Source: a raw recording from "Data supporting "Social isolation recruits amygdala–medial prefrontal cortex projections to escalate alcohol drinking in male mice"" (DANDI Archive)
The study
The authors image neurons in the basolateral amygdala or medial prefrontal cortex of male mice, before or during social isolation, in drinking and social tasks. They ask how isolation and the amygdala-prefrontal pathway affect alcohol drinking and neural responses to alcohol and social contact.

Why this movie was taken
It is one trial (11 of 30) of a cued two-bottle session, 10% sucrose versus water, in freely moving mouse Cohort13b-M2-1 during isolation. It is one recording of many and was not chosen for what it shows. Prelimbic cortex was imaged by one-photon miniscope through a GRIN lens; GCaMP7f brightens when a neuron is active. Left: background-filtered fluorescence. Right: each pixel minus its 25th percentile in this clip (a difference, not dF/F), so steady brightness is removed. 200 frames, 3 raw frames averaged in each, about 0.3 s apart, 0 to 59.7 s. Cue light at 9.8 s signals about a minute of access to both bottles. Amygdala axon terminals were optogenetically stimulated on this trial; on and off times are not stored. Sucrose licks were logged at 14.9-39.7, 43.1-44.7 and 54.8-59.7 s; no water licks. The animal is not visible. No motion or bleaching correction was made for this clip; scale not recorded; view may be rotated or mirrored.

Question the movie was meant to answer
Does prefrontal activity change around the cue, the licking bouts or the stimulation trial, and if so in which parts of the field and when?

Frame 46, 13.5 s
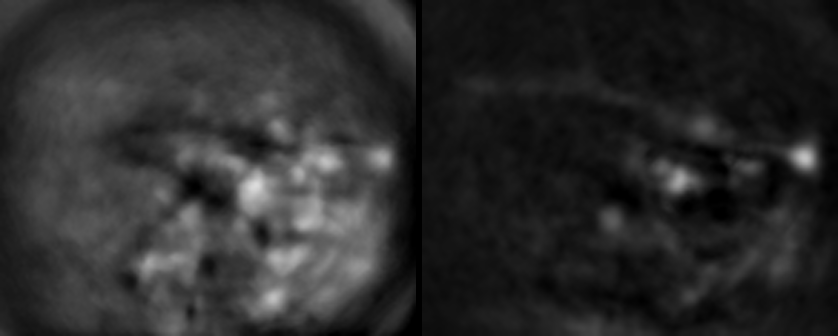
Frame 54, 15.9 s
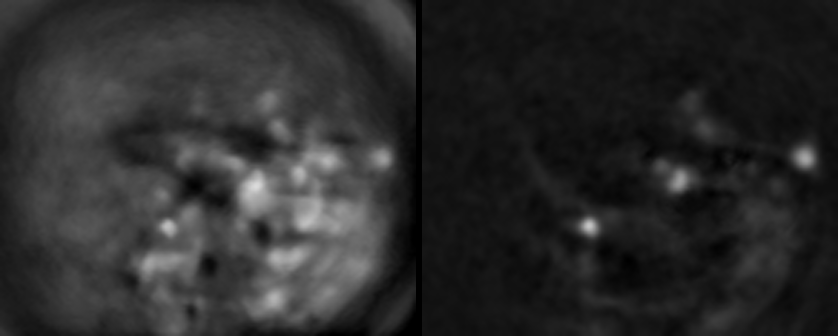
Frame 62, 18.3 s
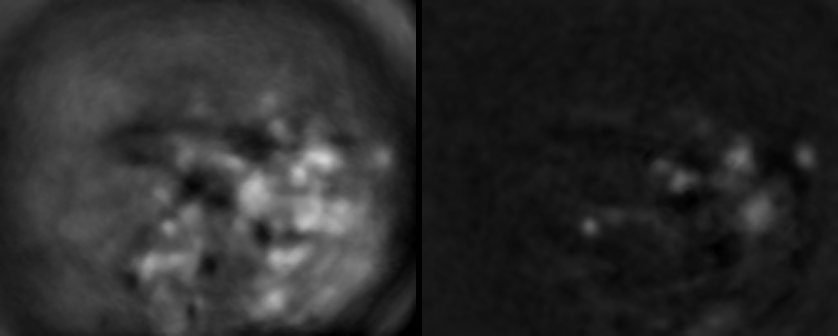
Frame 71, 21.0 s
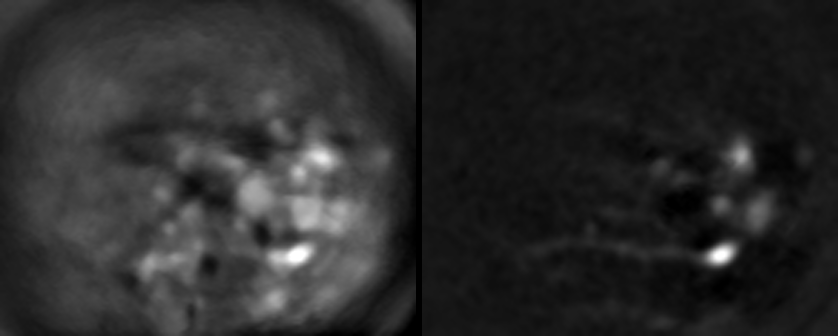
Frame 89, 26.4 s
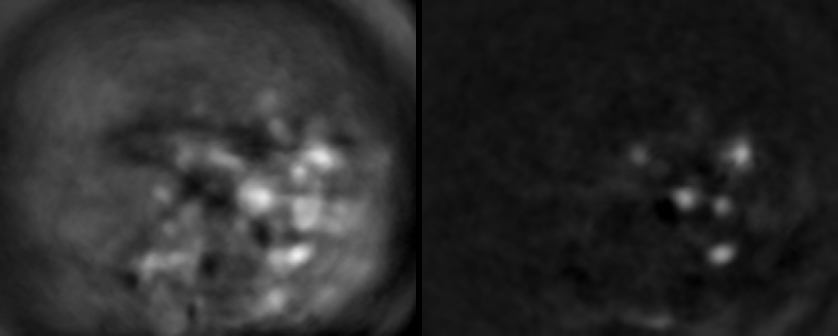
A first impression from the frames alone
A lens-edge neuron and its partner fire before two of three drinking bouts. Seen: the same edge site switches on at 12.9-13.5 s (first lick 14.9 s) and at 53.4-54.3 s (lick 54.8 s), and is fading once licking is under way. The neuron nearer the vessel is active at 10.2-11.7 s and at 54.3 s, so the same two sites recur before both bouts, but in the opposite order. Neither leads the 43.1 s bout, which followed only a 3.4 s pause, and the partner also fires alone at 46.2-47.7 s, away from licking. Inference: the edge cell could encode approach to the spout or the decision to start a new bout rather than licking or taste. Three bouts are few, and chance or stimulation remains possible.

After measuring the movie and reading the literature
One prefrontal cell fires just before drinking starts
In one mouse, a prefrontal neuron gave a brief burst that peaked about half a second to a second before the first lick in all three drinking bouts that began after a long pause (two in one session, one in an earlier session in which it is probably the same cell), but three bouts without video cannot show whether it signals approach, movement or a decision.

What could not be tested comes first: there is no video, and only one trial per session is available. The meaning of this activity is therefore open.

The question was whether a neuron at the lens edge, with a partner, fires before the mouse starts drinking. The edge neuron does, in 3 of 3 bouts that followed a long pause, in one mouse. It does not before the single short-pause bout. The partner does not hold up: it starts 0.4 s after the cue, fires again at 46 s away from licking, and has only a weak bump at 54 s.

In the main clip the edge cell has two events, starting at 12.9 and 53.4 s; first licks come at 14.9 and 54.8 s. Footprints match (r 0.96) and shifts are sub-pixel. The panel without baseline subtraction gives the same times, so the processing did not create them; averaging limits timing to 0.3 s. Activity ends before licking, and the later glow is decay. It is the only one of 44 cells to lead both long-pause bouts; time-shifted data give 0.0 such cells.

The useful test is the same mouse's session before isolation, on an unstimulated trial. After registration the corresponding soma fires once, starting at 44.7 s; the only bout begins at 45.9 s. It lies about 10 display pixels off, with matching neighbours, so identity is probable. One of 37 cells qualifies there and it is this one. But one qualifier is also what chance gives (mean 1.05), and other windows admit two or three. The weight rests on its being the same site, about 1 in 37.

Task events explain little. Methods give a 3-s cue before access, and stimulation from cue to retraction. Bottle entry, about 12.8 s, coincides with the first event and is a real confound. It cannot explain the other two, and the cell has no detected event at entry in the second session.

What is left is activity in the run-up to drinking. 'Approach or preparation' is inferred, about 55%; a movement or place signal and coincidence are each about 20%. Isolation, stimulation and pause length are not tested.

Prefrontal activity before drinking is known in rats, most nearly PMC6712204, and before sipper approach in PMC10972740. The source text read does not describe such a prefrontal cell, and its pre-bout baseline would tend to hide one. New here is one mouse cell with one repeat.

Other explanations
1. Coincidence or wrong cell match: about 20%. For: three events, cell chosen after seeing the main clip, second-session qualifiers at the chance number. Against: 0.0 chance qualifiers expected in the main clip, and the same site in the other session.
2. A movement, head posture or place signal that precedes licking: about 20%. For: no video; movement and place coding are known in rodent mPFC. Against: only three events in two minutes of free movement, which is weak evidence. It shades into the preferred account.
3. Response to bottle entry: about 3% as the whole account. For: Methods give a 3-s cue, so access starts at about 12.8 s and event 1 at 12.9 s. Against: no task event in the Methods falls at 53.4 or 44.7 s; no detected event at 12.8 s in the second session. It may cause event 1, which would leave two informative events.
4. Amygdala stimulation: about 1%. By Methods it runs from cue to retraction; the third event is on an unstimulated trial.
5. Motion, focus, edge shading, averaging or percentile subtraction: about 1%. Sub-pixel shifts, compact soma, same timing in the unsubtracted panel.

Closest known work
NEAREST: PMC6712204 (opened at keywords): rat mPFC tetrodes; population activity differs between drinking and non-drinking trials before fluid access ('intent to drink alcohol'). Same: prefrontal activity ahead of drinking. Differs: rats, alcohol, cue-locked, populations.
PMC10972740 (opened at keywords): Wistar rat prefrontal activity differs before approaching an alcohol sipper. Same: pre-approach activity. Differs: rats, alcohol, cued.
PMC3622888 (opened, Results read): rat mPFC neurons change at lick-bout onset in +/-200 ms windows (25.3% among bout-related analysis). Differs: around onset, not 1-2 s ahead.
PMC11888377 (opened at keywords): rat prelimbic imaging; stable lever-period activity patterns across sessions. Differs: lever pressing, ensembles.
PMC13633117 (source, opened): population responses after bout onset.
PMC6192657 (not opened, abstract opening only): movement and location in rat mPFC.
LEFT AS NEW: one mouse cell, probably the same in two sessions, whose burst leads self-paced sucrose bouts and peaks before the first lick.

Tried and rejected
- Edge cell and partner as a pair in 'opposite order': rejected.
- Motion, edge or processing artefact: rejected.
- Population-wide pre-bout recruitment: main clip 6 pre-bout counts against 2.2 expected (p 0.017), but the same mouse's other session and all four other mice are at chance. Not claimed.
- First onset detector called events about 0.6 s early, missed the edge cell's event 1 and listed three cells in the second session. Replaced after seeing this; the window was therefore tuned. Sweep of 18 settings: edge cell always qualifies in both clips, sole qualifier in both in 6.
- Process beside the soma as identity evidence: inconsistent between the two main events (best r 0.21), not used.
- An earlier version of this report said about one chance qualifier was expected in the main clip. The measured value is 0.0; the value of about one belongs to the second session.

